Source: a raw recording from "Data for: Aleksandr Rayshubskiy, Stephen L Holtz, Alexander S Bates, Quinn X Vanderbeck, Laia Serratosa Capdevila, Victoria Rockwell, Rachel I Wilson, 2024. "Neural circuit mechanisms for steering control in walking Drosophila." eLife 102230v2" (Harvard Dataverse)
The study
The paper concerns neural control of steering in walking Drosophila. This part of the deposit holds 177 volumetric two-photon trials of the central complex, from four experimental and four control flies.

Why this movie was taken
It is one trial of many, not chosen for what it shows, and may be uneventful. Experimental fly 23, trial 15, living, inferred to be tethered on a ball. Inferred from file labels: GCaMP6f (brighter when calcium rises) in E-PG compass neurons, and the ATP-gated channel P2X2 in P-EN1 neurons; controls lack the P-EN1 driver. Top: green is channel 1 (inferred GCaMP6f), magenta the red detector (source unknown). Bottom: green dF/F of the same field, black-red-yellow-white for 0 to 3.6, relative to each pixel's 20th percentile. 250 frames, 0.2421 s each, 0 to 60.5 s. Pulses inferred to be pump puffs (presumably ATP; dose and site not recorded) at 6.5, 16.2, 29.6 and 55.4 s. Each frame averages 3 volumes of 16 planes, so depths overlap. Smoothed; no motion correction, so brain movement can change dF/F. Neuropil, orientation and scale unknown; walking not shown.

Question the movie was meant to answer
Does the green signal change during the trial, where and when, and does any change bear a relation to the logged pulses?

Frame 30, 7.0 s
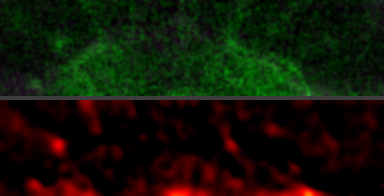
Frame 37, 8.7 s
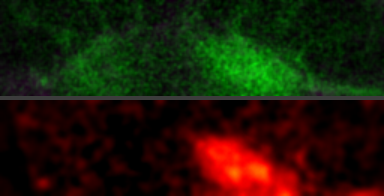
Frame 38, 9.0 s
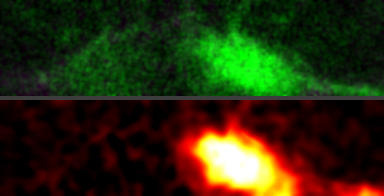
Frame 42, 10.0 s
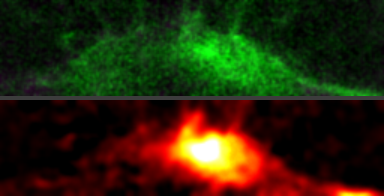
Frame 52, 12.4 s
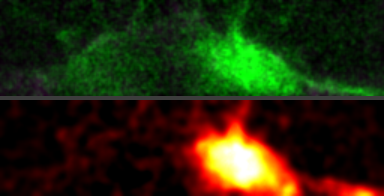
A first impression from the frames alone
All four pulses are followed by loss of the usual E-PG patch and a rise at one stereotyped site, with no visible sweep between them. Seen: the usual flank darkens and dF/F rises at nearly the same midline lower-edge spot after every pulse (7.0, 16.5 to 17.3, 29.9 to 31.1, 55.6 to 56.9 s). At 16.5 and 29.9 s the fading patch and the new site are visible together, with little raised signal joining them. Known: P-EN input offsets the compass bump around the ring. Inference: P-EN1 drive may make the bump jump to a fixed site by recruiting one and suppressing the other, rather than rotating it step by step. The starting site was similar each time, so a fixed destination and a fixed offset cannot be separated here. The fourth burst was already falling, and the route may lie outside the field.

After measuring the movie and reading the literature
Puffs send fly compass to one repeated spot
After each of four puffs meant to excite turning-signal neurons, a fly's internal compass activity left one side and appeared within about a second at nearly the same spot, a behaviour that the source paper already describes and used in its experiments.

Two tests that the reader's idea needs could not be passed here. Whether the compass bump goes to a set point or shifts by a fixed amount needs clear, varied starting positions; whether it jumps or sweeps needs faster, unaveraged images of the whole ring. Neither is settled.

The observation itself is sound. The EPG bump usually sits on the right flank of the imaged ring. After 4 of 4 pulses the flank falls to baseline within about half a second, although the fourth burst was already fading, and signal rises at the lower edge near the midline to dF/F 1.7 to 2.5, against at most 0.48 elsewhere. No random set of times matched in 20,000 draws, and the rise survives motion correction in 4 of 4. A small red rise of 11 to 26% accompanies it in 4 of 4, probably bleed-through. A rim streak, missed by the first reader, brightens clearly after 3 of 4.

The response repeats in 3 of 3 other driver flies, and 20 of 20 driver pulses tested land at the lower edge. The landing column is tight in flies 17, 22 and 23 but scattered in fly 19. I first took fly 22's varied starts as support for a set point; those starts prove to be noise. Fly 19 has varied starts and fits neither one destination nor one offset for all six pulses. The one pulsed control is flat but very dim, so PEN1 drive as the cause rests on the paper.

On the route, a full-height midway bump would have been seen in this movie and was not, but half-height travel would be at the limit, and real gradual drift passed the same test. In fly 19 the centroid moves through intermediate angles after 5 of 6 pulses. Averaging three volumes and 16 planes, slow indicator decay and the field border could make a sweep look like a jump. They could not create the pulse-locked rise.

The core is already in print. The source paper says puffing ATP on PEN1 dendrites makes the bump jump, that controls rarely do so, and that the bump tended to jump to the same location in every trial. A fixed pipette in the bridge driving the same columns is the ordinary explanation. It credits the jump to Green et al. 2019, which I could not open. Only the route is left, and it may differ between flies.

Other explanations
1. Fast rotation unresolved at 0.242 s with averaged depths and slow indicator decay. For: in fly 19 the centroid passes through intermediate angles after 5 of 6 pulses (though a centroid can average two patches), with intermediate residuals of about 0.4 to 0.7 after 4 of 6; the source calls it 'stimulus-locked rotation'. Against: no full-height midway bump in 4 of 4 pulses here. Not excluded; about 45% as the path in fly 23.
2. Fixed offset rather than fixed destination: for, similar starts in flies 17, 22 and 23 cannot rule it out; against, the source's statement and fly 19's unequal shifts (roughly 95 to 215 degrees). About 20%.
3. Motion or pressure artefact: against, the rise survives correction in 4 of 4 and shifts are under 2 px at two pulses. Under 2%.
4. Chance: 0 of 20,000. Under 1% for the rise; the fourth flank loss may be partly spontaneous.
5. ATP acting without P2X2 drive, or a red-channel-linked optical change: fly 03 is flat but too dim to decide; the small red rise in 4 of 4 fits bleed-through. The source's Figure 4B caption reports only occasional jumps in controls. About 3%.

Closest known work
PMC12279373 (source, opened): nearest known; same dataset and manipulation, with jump and same-location rule stated. Left over: only the frame-by-frame route, unresolved here.
PMC10881397 (opened): P2X2 and ATP in the bridge, but in PFL2 cells with steering outcome.
PMC5440168 (search abstract only): a population coding heading and angular velocity whose connections update the compass; no puff set point in what I read.
Green et al. 2019, cited by the source for the procedure and the jump: not opened (id PMC7688015 not in the collection). Green et al. 2017: not opened (PMC6320684); a recalled lead only.

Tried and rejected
Motion as cause: rejected after correction, 4 of 4. Chance: rejected for the rise. Set point from fly 22's scattered starts: withdrawn, those starts are noise. 'No red rise': withdrawn, a small rise exists in 4 of 4. Mixture fit as proof of a jump: rejected, real gradual travel passed it. 'Swap' in flies 17 and 22: withdrawn, residuals of 0.09 to 0.46 do not decide it. Fly 03 and fly 23 trial 24 as decisive negatives: rejected (dim; no bump).

